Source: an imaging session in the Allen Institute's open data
# In motor cortex, the same drink evokes a larger response after a longer wait

A mouse earned 89 drinks of water by way of a single neuron in its motor cortex. That neuron was supposed to become more active with practice, and it did not. Its neighbours did something more interesting. At the reward, four of them surged together while two others fell quiet, and the size of this exchange depended on how long the mouse had waited. After about ten seconds of waiting, the four cells reached nearly twice the level they reached after two or three seconds. The water was the same, and so was the licking.

The same exchange also occurred before the task began, at moments when the mouse probably moved. Drinking therefore seems to recruit a pattern that this patch of cortex already produces, at a strength that reflects the preceding seconds. This is evidence from 21 hand-picked cells in one session of one mouse.

## The circuit and the experiment

The upper layers of motor cortex contain excitatory pyramidal cells, which tend to fire in sparse bursts, and inhibitory interneurons, many of which are active most of the time. Other work has shown that both kinds respond to reward, and that their responses change in different ways with learning (Lee et al., 2022, eLife).

The cells here lay 170 micrometres deep in primary motor cortex, in layer 2/3, in a nine-month-old female. She carried a calcium indicator and the light-gated channel ChRmine in the VGLUT2 lineage of excitatory neurons. She had also received a virus that expresses the indicator jGCaMP8s in neurons of any class. A bright cell could thus be excitatory or inhibitory. Activity is given below as fluorescence above each cell's baseline, the level it falls to in quiet moments.

Each trial began with a sound and a water spout out of reach. The fluorescence of one cell, the conditioned neuron, drove the spout toward the mouth in about 13 steps. The first lick after arrival, typically 0.15 s later, released the water. Every trial ended this way, so reward cannot be separated from the act of drinking. The task lasted 16 minutes and followed nearly four minutes logged as having no stimulus. Afterwards, 20 cells from a separate list were watched during 38 minutes of targeted light stimulation.

## Three groups of cells were in place before the task

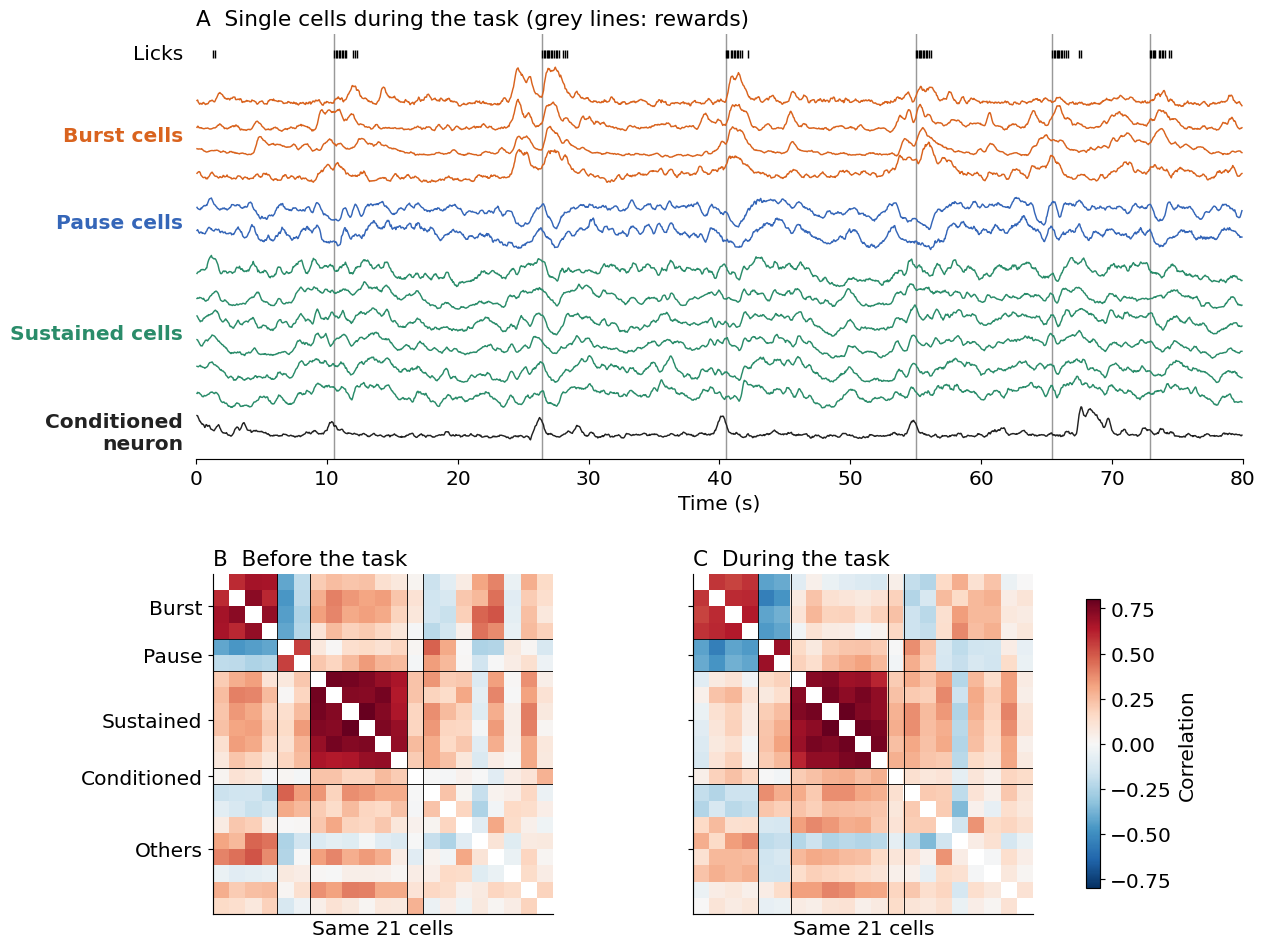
Twelve of the 21 cells fell into three tight groups, named here for how they behaved. Four burst cells were usually quiet and rose together for a second or two. Two pause cells were usually active and dropped out when the burst cells rose. Six sustained cells waxed and waned together over several seconds. The conditioned neuron belonged to none of these groups and fired brief, isolated events.

During the task, the average correlation between members was 0.59 for burst cells, 0.68 for pause cells and 0.73 for sustained cells. Burst and pause cells were opposed, at −0.44. The same three groups were present before the task, and the whole pattern of pairwise correlations matched between the two periods at 0.89.

Group members were not repeated views of the same pixels, because their moment-to-moment measurement noise was independent. Nor does a uniform glow from surrounding tissue explain the groups. It could not push cells in opposite directions, and the slow swings of the sustained cells were at most a quarter as large in the sparsely firing cells.

Cells that stay this closely matched probably share their inputs. The continuous activity of the sustained and pause cells also resembles that of identified interneurons in visual cortex (Dipoppa et al., 2018, Neuron). The groups may therefore be cell types, although nothing in this recording labels them.

## Reward recruits an exchange that also happens without it

Twenty of the 21 cells changed their activity around reward more than expected by chance, some of them already as the spout approached. The burst cells climbed from 38% above baseline to 75%, peaking 0.55 s after the water. The pause cells fell from 29% to 8%, reaching bottom at 0.65 s. Both were halfway back by about 1.4 s.

The exchange seems tied more closely to drinking than to the spout's arrival. On three trials the mouse took 3 to 7 s to collect her water. The burst cells averaged 34% just after arrival and 85% just after the delayed drink.

Yet water was not necessary. Before the task, the burst cells rose 18 times, or 5.8 times a minute, against 7.7 times a minute during it. These spontaneous bursts were as large as those in the task, and the pause cells dipped during 15 of the 18. The likeness went little further: across the other 15 cells, the pattern during a spontaneous burst matched the reward response only weakly, with a correlation of 0.3 or less. During the task, 38 bursts came well away from any reward or spout contact, and the pause cells dipped in 33.

The burst cells are thus not pure reward detectors. In 16 of the 18 spontaneous bursts the brain shifted sideways, in the same direction as during drinking and by a similar amount, which suggests that the mouse was moving. The cells probably follow an input that drinking engages strongly and that also comes on at other times, such as a movement command or a surge of arousal.

One candidate circuit involves VIP interneurons, which are activated by reward across the cortex and inhibit other inhibitory cells (Szadai et al., 2022, eLife). If the burst cells were VIP cells and the pause cells their targets, each reward would briefly release nearby pyramidal cells from inhibition. That assignment is a guess. Across the session neither group measurably led the other, so a common input with opposite effects fits equally well.

## The longer the wait, the stronger the exchange

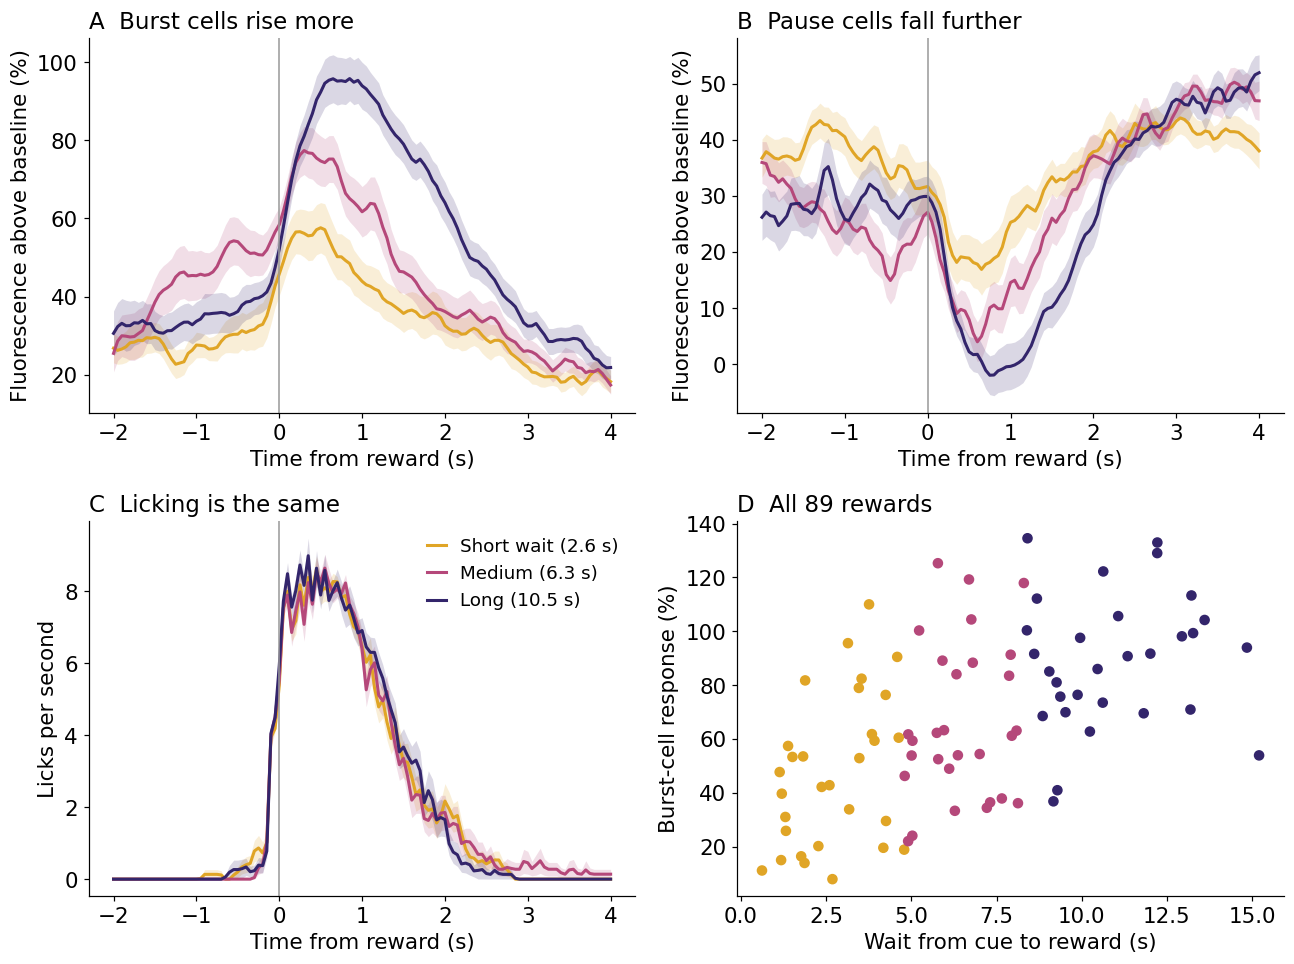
The wait from cue to water ranged from 0.6 to 15.2 s. The shortest, middle and longest thirds of trials had median waits of 2.6, 6.3 and 10.5 s. Between 0.2 and 1.5 s after the water, the burst cells averaged 48%, 66% and 89% above baseline on these trials. The pause cells averaged 23%, 13% and 4%. Across all 89 rewards, the rank correlation with waiting time was 0.58 for burst cells and −0.47 for pause cells. Shading in the figure shows standard errors.

The effect was visible in single cells. Eight of the 21 depended on the wait after allowing for time in the session and for the number of cells tested. Three burst cells were more active after long waits. Both pause cells, one sustained cell and two ungrouped cells were less active. The conditioned neuron showed no overall dependence (−0.09).

Several simple explanations fall short:

- The mouse did not drink more eagerly after long waits. She made 10.7, 10.8 and 11.2 licks in the first 1.5 s of the three kinds of trial.
- Long waits were commoner late in the session, but the burst cells showed the relationship within each third of it (0.41, 0.45 and 0.58).
- The cells were not merely carrying higher activity into the reward. The rise above their level just beforehand also grew with the wait (0.43).
- They did not seem simply to have had more time to recover. On long trials they reached 90% when they had already burst during the wait and 87% when they had not.

Brain movement is the most serious rival. Drinking shifted the tissue by under 2 micrometres sideways and about half a micrometre in depth. The shift in depth went with larger bursts and itself tended to grow with the wait, from 0.3 to 0.6 micrometres. Movement, sampled about once a second, could statistically account for about two thirds of the burst cells' average rise and one third of the pause cells' fall. However, slow sideways drifts two to three times larger changed the burst cells' resting brightness by no more than about 10%, and the bursts before the task lacked drinking's shift in depth. The dependence on waiting also remained, at 0.47, with movement, licking, prior activity and time in the session all taken into account. Activity and tissue movement probably both accompany a change in posture.

The burst cells therefore appear to receive an input that is stronger after a delay. The waits arose from the mouse's own brain activity, though, and a long one also meant a slower spout and a longer time since the last drink. In monkeys, dopamine neurons respond more strongly to a reward that follows a costly action (Tanaka et al., 2019, Nature Communications), and a similar signal could reach motor cortex. Alternatively, a mouse that has waited longer may be more startled by the water, or may move her body more, as the tissue shifts hint. Without measurements of pupil or limbs, this session cannot separate value from arousal or movement.

## Many cells repeat the same signal

The 21 cells together distinguished half-seconds of licking from other half-seconds with a score of 0.91 on held-out data, where 0.5 is chance and 1 is perfect. A typical single cell scored 0.62, four random cells 0.81 and eight 0.86. Each of the two best burst cells reached 0.81 alone, yet the 17 cells outside that group still scored 0.84 together. Tissue movement by itself scored 0.89, so the cells need not be signalling anything specific to the tongue.

The length of the wait was harder to recover. From the response after the water, all 21 cells predicted held-out waits with a correlation of 0.51, whereas mismatched trials never exceeded 0.27. The typical error was 2.4 s, against 2.8 s for always guessing the average wait. The four burst cells did as well as the whole set (0.50), and the other 17 did nearly as well (0.4 to 0.5). A typical single cell gave only 0.10.

Such early saturation is expected when cells share their fluctuations, since each extra cell largely repeats the others. A neuron listening to this group could make a rough guess at whether the wait had been long, but could not use it as a clock.

## The conditioned neuron drove the spout without improving

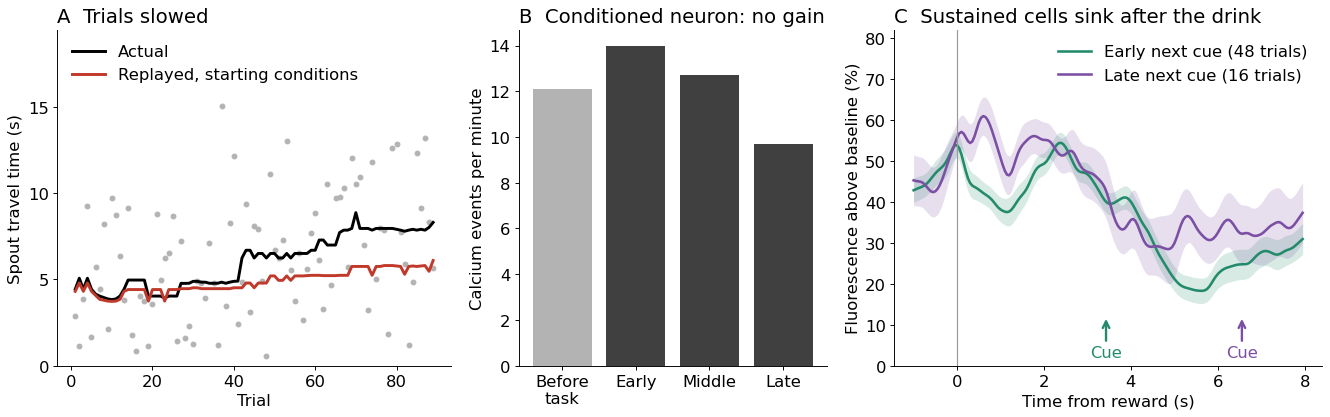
In the published version of this task, mice typically increase the conditioned neuron's activity within minutes, about 2.2-fold by the fortieth trial (Daie et al., 2026, bioRxiv preprint). This neuron produced 12.1 clear calcium events per minute before the task, and 14.0, 12.7 and 9.7 in its successive thirds. Its mean activity showed no significant trend, and it had no clear response to the cue. The spout's median travel time doubled, from 4.0 s in the first third to 8.0 s in the last.

The neuron did control the spout. Steps followed its fluorescence by about 0.1 s, and its trace reproduced the travel times to within a median of 0.2 s. But the threshold for movement lay so close to its resting level that small fluctuations and measurement noise also crossed it. The spout advanced 6.9 steps per second when the cell was visibly active and still crept at 1.2 steps per second when it was not. Creep supplied 48% of all steps, and 20 of the 89 trials finished with only small rises and no clear event. Trials could also last 100 s, against 10 s in the published task, so none failed.

Roughly half of the slowing probably came from the apparatus. The experimenter reduced the gain near trial 32. At trial 36 the measured signal dropped abruptly across cells, by about a tenth of this neuron's resting level, and a lower threshold from about trial 48 partly compensated. With the starting settings and that drop undone, the neuron's late activity would have delivered the spout in 5.9 s, give or take a second depending on the drop's exact size. Its activity from before the task would have done so in 3.8 s, as quickly as in the first trials.

A plausible reason for the lack of learning is that water depended too weakly on this cell. Patience was enough. The largest reward responses in its neighbours also followed the slowest trials, when the conditioned neuron had contributed least per second. If those responses help to strengthen recently active synapses, they would have favoured the wrong trials. This is speculation: larger bursts were not followed by any detectable change in the conditioned neuron, and one session cannot show why learning failed.

## The sustained cells wind down after each drink

The sustained cells were active as the spout arrived and, after a brief dip, stayed active for about three seconds after the water. They then sank into a lull just as the next trial usually began, from 40% above baseline in the 1.5 s before its cue to 24% between 1.5 and 3 s after it. They fell on 65 of 88 trials and had recovered to 47% by the half-second before reward.

The lull kept time with the drink rather than the cue, as panel C above shows. On the 16 trials whose cue came more than 5 s after the previous water, the cells had already sunk and did not fall further, averaging 34% before the cue and 35% after it.

The conditioned neuron tended to fire when this group was active. It was in a clear event 19% of the time when the sustained cells were in the top third of their range, and 4% of the time when they were in the bottom third. The same tendency was present before the task. The sustained cells gave little advance warning, however: their level just beforehand did not reliably predict an event.

These six cells may report the overall drive to the local network, as inhibitory cells that pool many excitatory inputs would. On that reading, most trials started just as the network was settling down, and the cue did little to rouse it.

## Light-driven responses barely spread, and two cells stopped recovering

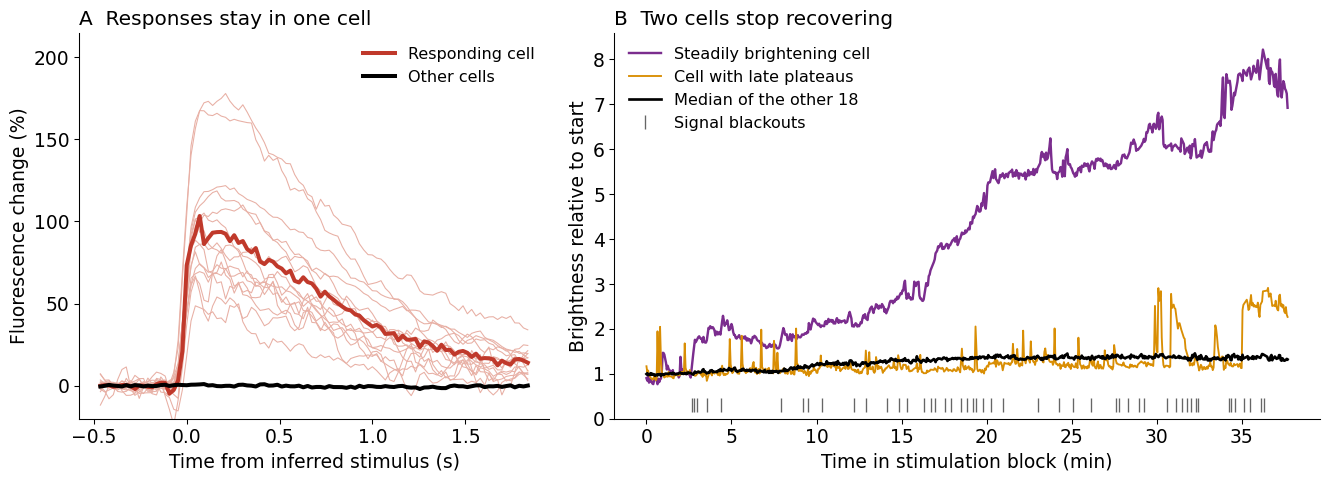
The stimulation block was logged as 1,053 stimuli of four targets each, with some stimuli described as very long. Their times and positions were unavailable, but the cells revealed a regular beat of 2.13 s. Fifteen of the 20 cells fired on that beat, even when it was estimated from the other 19 alone. Half of all abrupt calcium rises came within about 0.1 s of it, against 10% expected by chance. A typical detected response peaked at 92% above baseline and halved in 0.8 s.

These responses barely spread among the watched cells. Of 876 usable beats, 393 activated one of the 15 cells and only three activated two, whereas independent responses would have coincided about 64 times. Each stimulus was probably aimed at no more than one of them. While the responding cell rose by 86% on average, the others changed by 0.2%. The strongest sign of influence among 270 directed pairs was a rise of about 6%, at the edge of what could be detected. This fits a network in which a single cell has little power over most others, though the distances between these cells are unknown and weak connections would have been missed.

Two cells changed lastingly. One grew 7.5 times brighter over the block, while the typical cell brightened 1.3-fold. The signal from all cells blacked out 49 times, always starting on the beat, probably because the light detector shut down. This cell came back brighter after 41 of those blackouts, whereas the others did so after 20 to 28, about chance. A second cell responded briefly for half an hour, then began to hold long plateaus and ended at about 2.5 times its starting brightness.

The likeliest explanation is that repeated stimulation injured these cells and left them unable to clear calcium, though the images needed to confirm this were not available. The stimulation came after the task and cannot have affected the reward responses.

## What the session adds

This patch of motor cortex kept its groups intact from rest to task, and its conditioned neuron gained nothing from 89 rewards. Even so, its response to water varied systematically with what had come before. Delivering water after delays set by the experimenter, with labelled interneurons and tracking of pupil and limbs, would show whether the burst cells signal the cost of waiting or the animal's reaction when the wait ends.

